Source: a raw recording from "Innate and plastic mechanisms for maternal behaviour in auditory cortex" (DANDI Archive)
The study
Isolated mouse pups emit ultrasonic distress calls, and virgin females can learn to retrieve them while co-housed with a mother and litter. The authors image calcium in excitatory or inhibitory auditory cortex neurons of female mice during tones, pup calls and calls morphed in tempo. They ask how much sensitivity to calls is innate and how experience and oxytocin shape it.

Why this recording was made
It is one of many, not chosen for what it shows, and may be uneventful. Mouse NV103 (C57BL/6) is a pup-naive virgin never co-housed, a control for hearing calls under the microscope on three consecutive days; this is day 2. One grey panel shows in vivo two-photon imaging of a calcium indicator (type not recorded) in excitatory neurons; a cell brightens as calcium rises with firing. Calls with changed intervals between syllables were played; the session name includes 61f, listed as a prototypical call. Sound times are not stored, so no change can be tied to a sound. The excerpt lasts 58.62 s (230 frames, about 0.26 s apart; raw frames 1447-1680 of 2020). It is a 5-frame running mean (1.3 s), so fast changes are blurred. Fine flicker is photon noise; motion and bleaching are uncorrected. Contrast is fixed; scale and orientation are unknown.

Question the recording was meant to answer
Do excitatory neurons of a pup-naive female respond to pup calls, and does changing call tempo alter any response?

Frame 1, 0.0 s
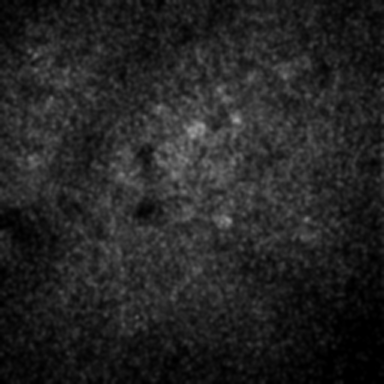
The auditory cortex here is a mesh of excitatory neurons carrying a calcium indicator, their cell bodies embedded in neuropil, the tangle of dendrites and axons through which they exchange signals. Sound normally reaches them from the auditory thalamus and through local connections. When a neuron spikes, voltage-gated channels admit calcium, which the indicator reports as a brightening that outlasts the spikes. Inhibitory neurons are unlabelled here, but in auditory cortex generally they limit which excitatory cells fire and for how long, so responses to a sound are often sparse. The experiment asks whether this pup-naive female's cells respond to pup calls, and whether altered syllable intervals, to which rhythm-sensitive circuits could be tuned, change that response.

At this moment most of the population shows no strong calcium signal. Three compact spots, probably cell bodies, stand out modestly above the diffuse neuropil: two close together near the centre of the tissue and one further away. A single frame cannot separate recent firing from high resting calcium or strong indicator expression; a rise and decay would favour firing. The dark gaps among the cells are probably blood vessels, which exclude the indicator, while the dim margins may reflect uneven expression or illumination.

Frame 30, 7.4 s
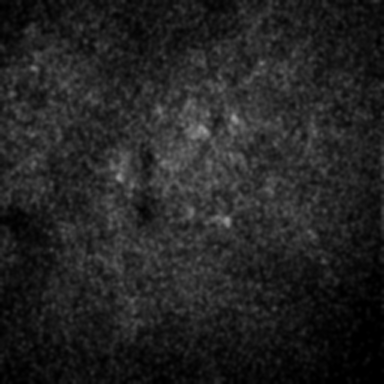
Most of these excitatory neurons stay near their resting calcium level, with no shared rise of the kind a strong, synchronous response to sound would give. The three spots noted earlier persist for seven seconds without a clear rise and decay, which favours high resting signal or strong expression over a burst of firing. Two of them at times resolve into a bright rim around a dimmer centre, supporting the reading that they are cell bodies whose indicator is largely kept out of the nucleus.

One possible exception is a thin, beaded line below the vessel-like gaps, which brightens near 6 s and has largely faded by 7.4 s. It is probably a dendrite or axon in which calcium briefly rose, from back-propagating spikes or local synaptic input, with no active cell body in view. A spot beside the upper gap is brighter at 7.4 s, but the gaps have also changed outline, so a small focus shift could explain it.

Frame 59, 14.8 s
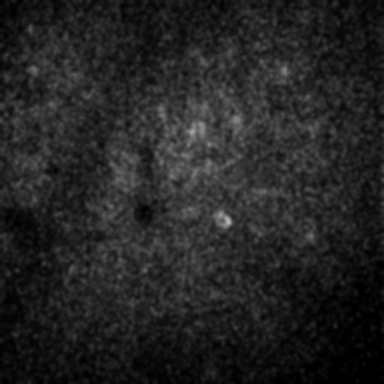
One excitatory neuron, the more isolated of the three noted earlier, now stands out more clearly. From a small, lopsided patch at 7.4 s, it becomes a complete bright rim around a dim nucleus by 14.8 s, confirming that it is a cell body. Its signal is about a quarter higher by then, so calcium may be rising in its cytoplasm after a few spikes, but the change in shape suggests that the imaging plane has also moved nearer the cell's middle. A later decay with the ring still intact would favour firing.

Before that, near 8.7-9.5 s, the larger central cell brightens by about a third and then drops back by 9.7 s, probably a small calcium transient. It is not alone: the diffuse neuropil rises by about 4% across most of the field at the same moment, and two faint cells far from it also emerge, fading over the next few seconds. Neuropil signal pools many axons and dendrites (in mouse visual cortex it is coherent across the cortical surface, PMC5519560), so this may be a weak shared event in which few cell bodies fire visibly. A movement toward brighter tissue could contribute; the spot beside the upper gap is gone by 8.7 s and the gap outlines still change. No sound time is available to tie the event to a call.

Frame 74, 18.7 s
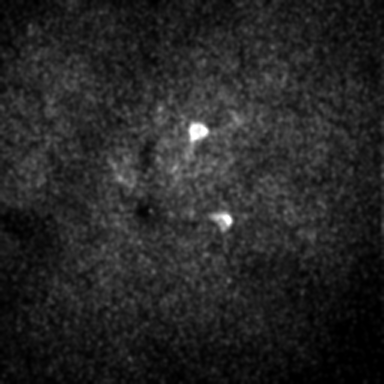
Two excitatory neurons now fire strongly, probably in bursts, while the other cell bodies in view stay quiet. The isolated cell first dims until about 17.4 s with traces of its ring remaining, which modestly favours a small earlier calcium transient over focus alone. It then climbs from 17.7 s to a peak near 18.7 s. The larger central cell is still faint at 18.4 s, then more than doubles between consecutive frames to become the brightest by 18.7 s, with a tapering process below its body, probably a dendrite, also visible. Calcium entry through voltage-gated channels during repeated spikes would explain such steep rises. A focus shift may alter the isolated cell's outline, but it cannot easily explain both jumps while the central cell's close neighbour stays dim.

The isolated cell leads by nearly a second. Averaging smears both onsets equally, so the order is real, and the gap is long for cells driven by one brief sound onset; one may follow a different part of the same input, or need longer to reach threshold. The diffuse neuropil is also beginning to brighten by 18.4-18.7 s, which suggests that many axons and dendrites are active around these cells. That favours shared input, from a sound or spontaneous network activity, over two unrelated bursts. Inhibition could be keeping firing of cell bodies sparse; it is not measured here.

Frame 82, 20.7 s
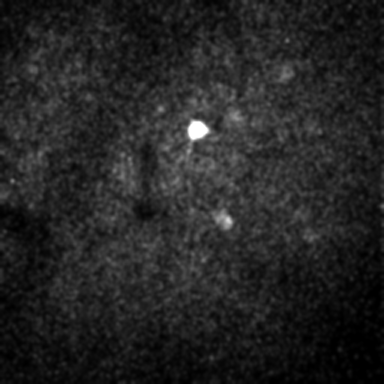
The two neurons now diverge. The larger central cell keeps accumulating calcium until about 19.7 s, while the isolated cell is already recovering. The central cell's body fills to the display ceiling by 18.9 s, and from then until 20.0 s its dendrites stand out: the thick process below and thinner ones on other sides. Back-propagating spikes probably opened calcium channels along these branches, confirming that a whole neuron was active, probably in a longer or stronger burst than its partner's. Its own decline then begins: the saturated core shrinks by about a third between 19.7 and 20.7 s although its middle is still at the ceiling.

Its dendrites dim over the same second, leaving only a faint stub below the body. Thin branches, with more membrane per volume, generally clear calcium faster, though a small focus shift could add to the difference.

The isolated cell falls from 18.9 s to about 19.7 s and then levels off well above rest, as expected when pumps and exchangers outpace entry and a few spikes perhaps continue.

The wider tissue took part briefly. Diffuse neuropil rose by about 4-5%, most around the central cell, peaked near 19 s and was back near rest by 20.7 s. Some of that light could come from the central cell's own fine branches, but the rise extends well beyond its visible arbor, so it is more likely a short population event in which only two cell bodies in view fire strongly.

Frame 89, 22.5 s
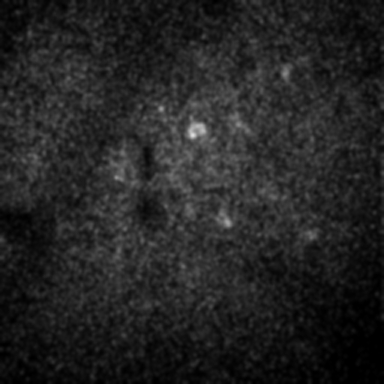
The larger central neuron is now clearing its calcium, probably because its firing has slowed or stopped, letting pumps and exchangers outpace entry. The saturated core of its body keeps shrinking, has almost gone by 21.5 s, and by 22.0 s the body is a dimmer rim around a darker centre. That returning nuclear outline suggests a healthy cell recovering from activity, not a damaged one filled with indicator. Its peak is still hidden by saturation, so prolonged firing and slow recovery from one large burst cannot be separated. The vessel-like gaps also change outline between 21.5 and 22.0 s, so focus may exaggerate the fall.

Its lower dendrite stays faintly visible until 21.2 s, then is lost as the body dims. The isolated cell continues fading to a small patch, well ahead of its partner. The neuropil is back at rest, and no other neuron takes over with comparable firing, so strong firing in this episode remained confined to two cell bodies in view.

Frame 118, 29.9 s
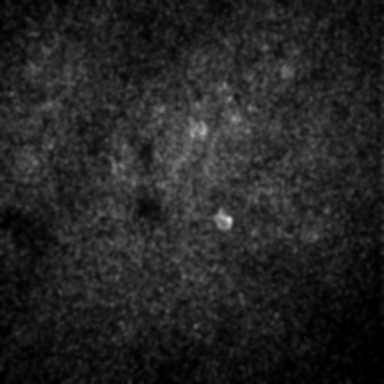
The isolated neuron becomes active again without its former partner, so the two cells are not locked into a common response. Its calcium signal climbs by 25.1 s, peaks near 26.1 s, falls by 28.7 s and rises again by 29.9 s, probably from two further bouts of spikes. Meanwhile the larger central cell keeps clearing calcium until about 25 s, then holds as a faint ring. The earlier near-coincidence could still reflect shared input, but these cells now differ in their drive or threshold.

The central cell's close neighbour also brightens at 25.1 s and fades over the next one to two seconds, a probable brief transient and its first clear one. Repeated sounds could evoke such recurrent, sparse firing, but so could spontaneous activity.

Focus weakens this reading a little: the isolated cell tends to be dimmer when the upper vessel-like gap looks longest, so tissue movement may exaggerate its rises and falls. The diffuse neuropil stays within about 1% of rest, so unlike the paired burst these smaller transients come without any visible population event.

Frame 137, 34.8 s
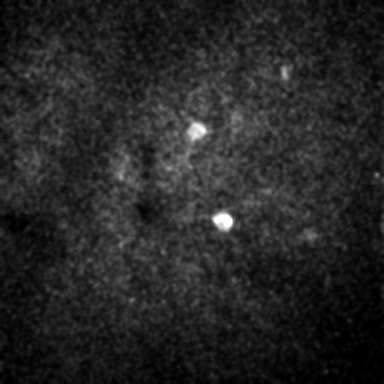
The isolated neuron fires in at least two probable bouts, and its central partner joins only the second. The isolated cell dims at 30.7 s, jumps at 31.5 s and reaches the display ceiling by 32.3 s while the central cell stays a faint patch. Its calcium partly clears by 33.3-34.0 s, then rises again from 34.3 s. The central cell follows about half a second later, nearly doubling in one frame at 34.8 s, with its lower dendrite faintly reappearing.

This second near-coincident rise, 16 s after the first, again has the isolated cell in the lead, which makes some shared input more plausible. The solo bouts suggest that the isolated cell also receives other drive or has a lower threshold. A repeated sound, spontaneous network activity or chance could still explain the pairing.

The isolated cell's outline differs between its bright and dim phases, so focus may exaggerate the swings, though it poorly explains saturation. The diffuse neuropil rises by only 2-3% during the solo bout at 32 s and is climbing more steeply at 34.8 s, so the wider circuit seems more engaged when both cells fire. The central cell's close neighbour does not join in, and firing of cell bodies remains sparse.

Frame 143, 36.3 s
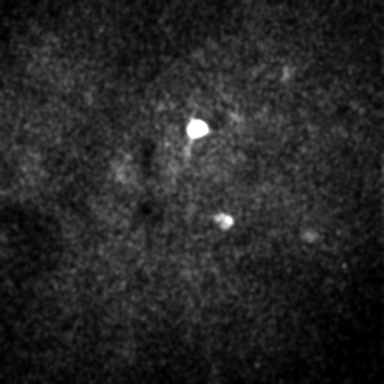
The paired burst is now part of a brief, widespread rise in activity. The diffuse neuropil brightens by about 10% across most of the field, the largest such event so far, peaks near 35.8 s and is already falling by 36.3 s. Neuropil signal pools axons and dendrites of many cells (in mouse visual cortex it is coherent across the cortical surface, PMC5519560), so a broad input or local network event probably reached this patch of cortex, while few cell bodies in view fired strongly. A patch beside the upper vessel-like gap also brightens, as it did around 19 s.

Within that event the earlier sequence repeats. The central body reaches the display ceiling by 35.1 s, its saturated core grows until about 35.8 s, and it is only just shrinking at 36.3 s. Its lower dendrite brightens from 35.1 s and is clearest near 35.6-35.8 s, with a short process on another side, consistent with spikes propagating back from the body and opening dendritic calcium channels. The far part of that dendrite has faded by 36.3 s, perhaps through faster clearance in a thin branch.

The isolated cell stays near the ceiling until about 35.6 s, then dims to an uneven patch, as if its firing has slowed and calcium removal dominates. This recurring order, isolated cell first to rise and first to recover, suggests a shared trigger acting on cells with different drive, excitability or calcium handling, though two episodes cannot exclude chance. The close neighbour shows no clear transient.

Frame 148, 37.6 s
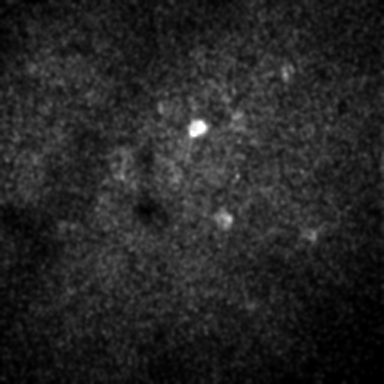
Both neurons are now clearing calcium, probably because their firing has slowed or stopped and pumps and exchangers outpace entry. The central cell's decline is apparent before its middle leaves the display ceiling: the saturated area shrinks steadily from about 36.1 s, and darker patches appear inside it by 37.4-37.6 s. It spent roughly two and a half seconds at the ceiling, close to the first episode, so the two bursts may have been similar in size, although saturation hides both peaks.

Its lower dendrite thins and dims but remains faintly traceable to 37.6 s, so its clearance is gradual. The isolated cell, further into recovery, falls to a modest patch with a hint of a ring at 37.4 s, supporting real calcium loss from an intact cell body.

The diffuse neuropil drops back to rest by about 36.9 s, well before the central body empties. Its event was therefore short, and the central cell's long signal reflects its own firing or slow calcium removal, not lasting activity around it. The lower vessel-like gap looks wider as the haze of neuropil light fades, which needs no large focus shift. No other neuron in view shows a comparable rise.

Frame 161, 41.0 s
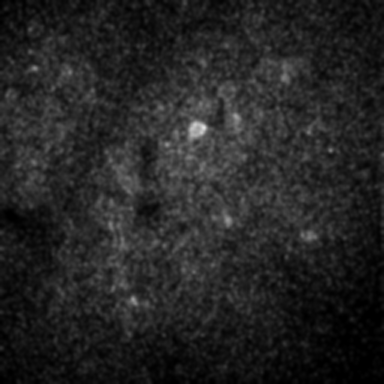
The central neuron probably fires another burst, this time without its isolated partner. Its calcium first clears until a complete rim surrounds a darker nucleus at 38.7 s, then its body returns to the display ceiling at 39.2-40.2 s, with a short process above it and a faint trace of the lower dendrite. By 40.4 s calcium is falling again, and the nuclear outline is back by 41.0 s. The saturated core grows to less than half its earlier size and clears faster than in the previous two bursts, so this bout probably involved fewer spikes.

The diffuse neuropil rises by about 4% at the same time, so this is also a population event, although the isolated cell keeps fading throughout. Each cell can therefore be active alone, which weakens my suggestion that the isolated cell simply has a lower threshold; partly separate inputs fit better.

The central body changes from round to angular as it brightens, so focus may add to the jump. At 40.4-41.0 s a new vessel-like gap and a faint ring-shaped cell suggest tissue movement. Wavy paired lines below the lower gap appear too, in the place where the beaded process brightened near 6 s and with its brightest bead again visible. They are probably that same process: calcium may have risen in it once more, with movement blurring it, or movement may simply have brought it into view.

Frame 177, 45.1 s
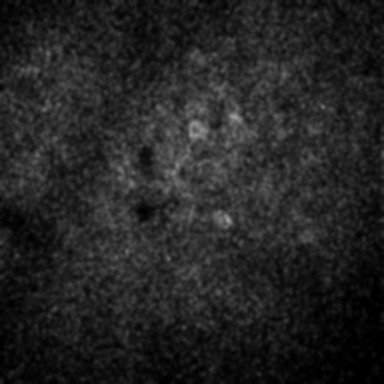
The central neuron is recovering from its solo burst, as pumps and exchangers return its calcium toward rest. Its body falls until about 41.5 s, then brightens again by some 15% to a small peak near 42.8 s before dimming to a faint rim around a dark nucleus by 45.1 s. A few extra spikes during recovery could explain that bump, but its outline also splits into two lobes at the time, so focus is an alternative. The neuropil stays at rest, so nothing suggests a wider event.

The isolated cell stays modest, changing from a small patch to a faint ring by 45.1 s without a steep rise, which suggests a shift toward its middle rather than renewed firing. The close neighbour is slightly brighter and more compact at 43.8-44.3 s, too little to call a transient.

The wavy lines and faint ring-shaped cell are gone by about 42 s. A calcium transient clearing from the thin process and a return of the tissue to its earlier position would both look like this. A faint branching thread below the central cell at 45.1 s is probably a process entering focus, since the body is not brightening.

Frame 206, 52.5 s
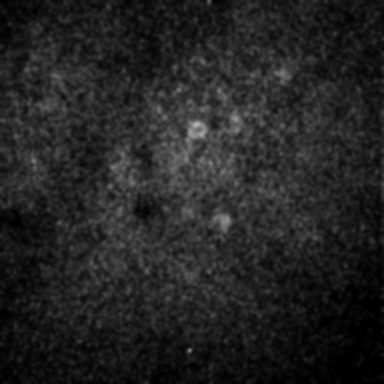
The excitatory neurons have returned to a quiet state, with no burst like the earlier ones for more than seven seconds, and the diffuse neuropil is at its flattest. Neither the central nor the isolated cell nears the display ceiling. Those bursts took seconds to clear, so one is unlikely to have been missed here. If the two paired episodes, 16 s apart, marked a regular shared drive, a third would fall near 51 s. The central cell does brighten by about a quarter from 49.4 s to a small peak near 50.4 s, but the isolated cell and the neuropil do not move with it, so no third joint event appears. A fixed rhythm therefore looks less likely, although sound timing is unknown and a trigger could fail on some occasions.

The central cell loses its ring by 46.3 s, and after that small rise it dims at 51.2 s and regains a clear ring at 52.5 s. It tends to be faintest when the upper vessel-like gap is longest, so tissue movement probably explains part of this; a few spikes could explain the rest. The thread seen at 45.1 s vanishes without a burst, supporting focus as its cause. The isolated cell stays modest, and a faint spot farther away comes and goes, too weakly to call firing.

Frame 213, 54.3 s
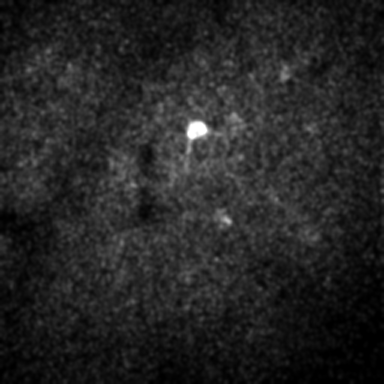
The central neuron breaks the quiet with another strong burst, and again its isolated partner does not clearly join. Its ring fills in by 53.2 s, the body brightens by 53.8 s and nears the display ceiling at 54.0 s, and by 54.3 s it is saturated. The lower dendrite appears at 54.0 s and lengthens by 54.3 s, with a short process toward the close neighbour, as expected if back-propagating spikes admit calcium along the branches. The rise is probably steeper than it looks, because averaging stretches it, yet it builds over several frames where the paired episodes jumped in one, so firing may have ramped up more gradually.

Focus is an unlikely main cause: this cell was earlier faintest when the upper vessel-like gap was longest, yet now it brightens as that gap lengthens. The isolated cell only becomes a small, brighter patch, which the same shift could explain.

This burst comes about 19 s after the second paired onset, so it does not restore a regular shared rhythm. The close neighbour stays quiet, but the diffuse neuropil is starting to rise, about 2% by 54.3 s, so the burst may again belong to a wider event, whether sound-evoked or spontaneous.

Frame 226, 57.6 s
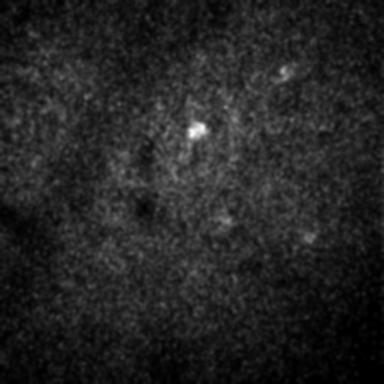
The central neuron completes what is probably its longest burst in view, then begins clearing calcium. Its body is at the display ceiling from 54.3 s to 57.1 s, about three seconds against roughly two and a half in the paired episodes, though saturation hides how large each peak was. The signal steps up a second time near 55.3 s, as if a further run of spikes followed the first. The lower dendrite is brightest and reaches farthest around 54.8-55.8 s, seeming to bend or fork beyond its first stretch. It then shortens while the body is still saturated, as if the thin branches clear first. By 57.6 s the body is a patchy remnant, a fall steep enough that focus may add to calcium removal.

That second step coincides with a wider event. The diffuse neuropil peaks about 4-5% above rest near 55.3 s and settles by 56.6 s, and the isolated cell shows a partial ring, about a fifth brighter, at 55.3-55.8 s before fading. A few spikes in the isolated cell are therefore plausible, though not a matching burst. The thin beaded process below the lower gap appears again at 54.8-55.3 s and is gone by 55.8 s, in the same place as near 6 s and 40-41 s. Its return favours recurrent activity in one axon or dendrite, but movement could still explain it. Two distant cells look clearer by 57.6 s, probably from focus.

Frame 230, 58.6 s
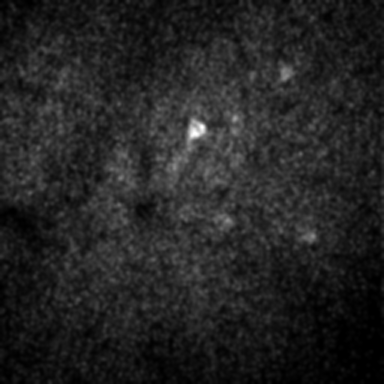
The central neuron still holds much of its calcium from the last burst. Its body stays bright instead of fading on, and a narrow dark nucleus opens inside a sharper, triangular rim by 58.4-58.6 s. That outline, tapering into the lower dendrite, suggests a pyramidal cell. The dendrite becomes traceable farther from 58.1 s, so a few more spikes are possible, but the upper vessel-like gap also lengthens and the close neighbour becomes a compact spot, so a focus shift is more likely. Focus therefore probably exaggerated the steep fall I described at 57.6 s.

The isolated cell loses its partial ring and shows no new burst; the distant cells barely change, and the neuropil is at rest.

Across the excerpt, strong firing of cell bodies was confined mainly to two neurons, twice nearly together and otherwise separately. Each large burst of the central cell nevertheless came with a brief, weak rise of neuropil across the field, so these sparse cells probably fired within wider population events. Such events could be evoked by calls or spontaneous. Without sound times, this excerpt cannot establish a call response or any effect of tempo.

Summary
Excitatory neurons of the auditory cortex integrate thalamic and local input. When they spike, calcium enters through voltage-gated channels, and pumps and exchangers then remove it over seconds. Here strong firing of cell bodies was confined mainly to two cells, but it was set in brief, weak events that spread through the surrounding neuropil.

Both cells were quiet at first, apart from a small rise of the central cell and the neuropil near 9 s. The isolated neuron then rose from 17.7 s and the central neuron about a second later, at 18.7 s. The central neuron was still saturated at 20.7 s, with its dendrite visible, while the isolated neuron was already recovering. The isolated cell then probably fired alone, near 26 s and 32 s. A second joint episode repeated the order: the isolated cell rose from 34.3 s and the central cell from 34.8 s, with the central cell still saturated at 36.3 s. The central cell burst alone at 39.4 s, and both were quiet by 45.1 s, their dark nuclei visible again. Its last burst began near 53.5 s, and calcium was still raised at 58.6 s. The neuropil rose by about 4-5% near 19, 40 and 55 s and by about 10% near 35.8 s, each time with a central burst, and settled within about two seconds. Focus shifts may have altered the apparent size of several smaller changes, and inhibition, which could keep firing sparse, was not measured.

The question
This movie does not answer the question. It shows that a few excitatory neurons in this pup-naive female can fire strongly during the session: the central cell at 18.7-21.2, 34.8-37.6, 39.2-40.2 and 54.0-57.1 s, and the isolated cell at 18.7, 32.3 and 34.8 s. Without sound times, calls, tempo-changed calls and spontaneous activity cannot be told apart. The neuropil rises show that many processes were active together at the central cell's bursts, which fits either sound-driven input or spontaneous network events. The solo bouts of the isolated cell, with little or no neuropil change, show that shared events were not the only drive. The uneven spacing of bursts does not argue against sound, since the stimulus schedule is unknown. Sparse firing is expected either way: in awake rat auditory cortex, sounds typically drive high rates in fewer than 5% of neurons at any instant (PMC2214813).

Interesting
First, every strong burst of the central neuron came with a field-wide neuropil rise, while most cell bodies in view stayed dim. Neuropil signal pools the axons and dendrites of many cells (PMC5519560), so the central cell may be one of few whose threshold such input crosses. I am fairly sure of the coincidence, less sure that movement adds nothing to it. Aligning neuropil and cells to sound onsets, with motion recorded, would test this.

Second, in both joint episodes the isolated neuron rose first, by about 1 s and 0.5 s, and recovered first. The two cells may share input but differ in excitability, inhibition or calcium handling. Confidence is low, with only two episodes. Cross-correlation over the full session against shuffled data, then paired electrical recording with calcium imaging, would test this.

Third, the central cell's dendrite lit up with its body and often dimmed first (by 20.5 s, 36.3 s, after 55.8 s). This fits back-propagating spikes and faster clearance in thin branches. I am fairly sure that the dendrite belongs to this cell, but less sure about clearance, because the body saturates. Fast volumetric imaging with unsaturated detection would separate these.

Fourth, a thin beaded process below the lower vessel-like gap brightened near 6 s, at 40-41.5 s and at 54.8-55.3 s in the same place, and a process also lights up there in another recording of this mouse from the same day. It is probably an active axon or dendrite whose cell body lies out of view. Confidence is moderate, because movement could still bring it into focus. A second, calcium-insensitive fluorophore would distinguish movement from calcium entry.

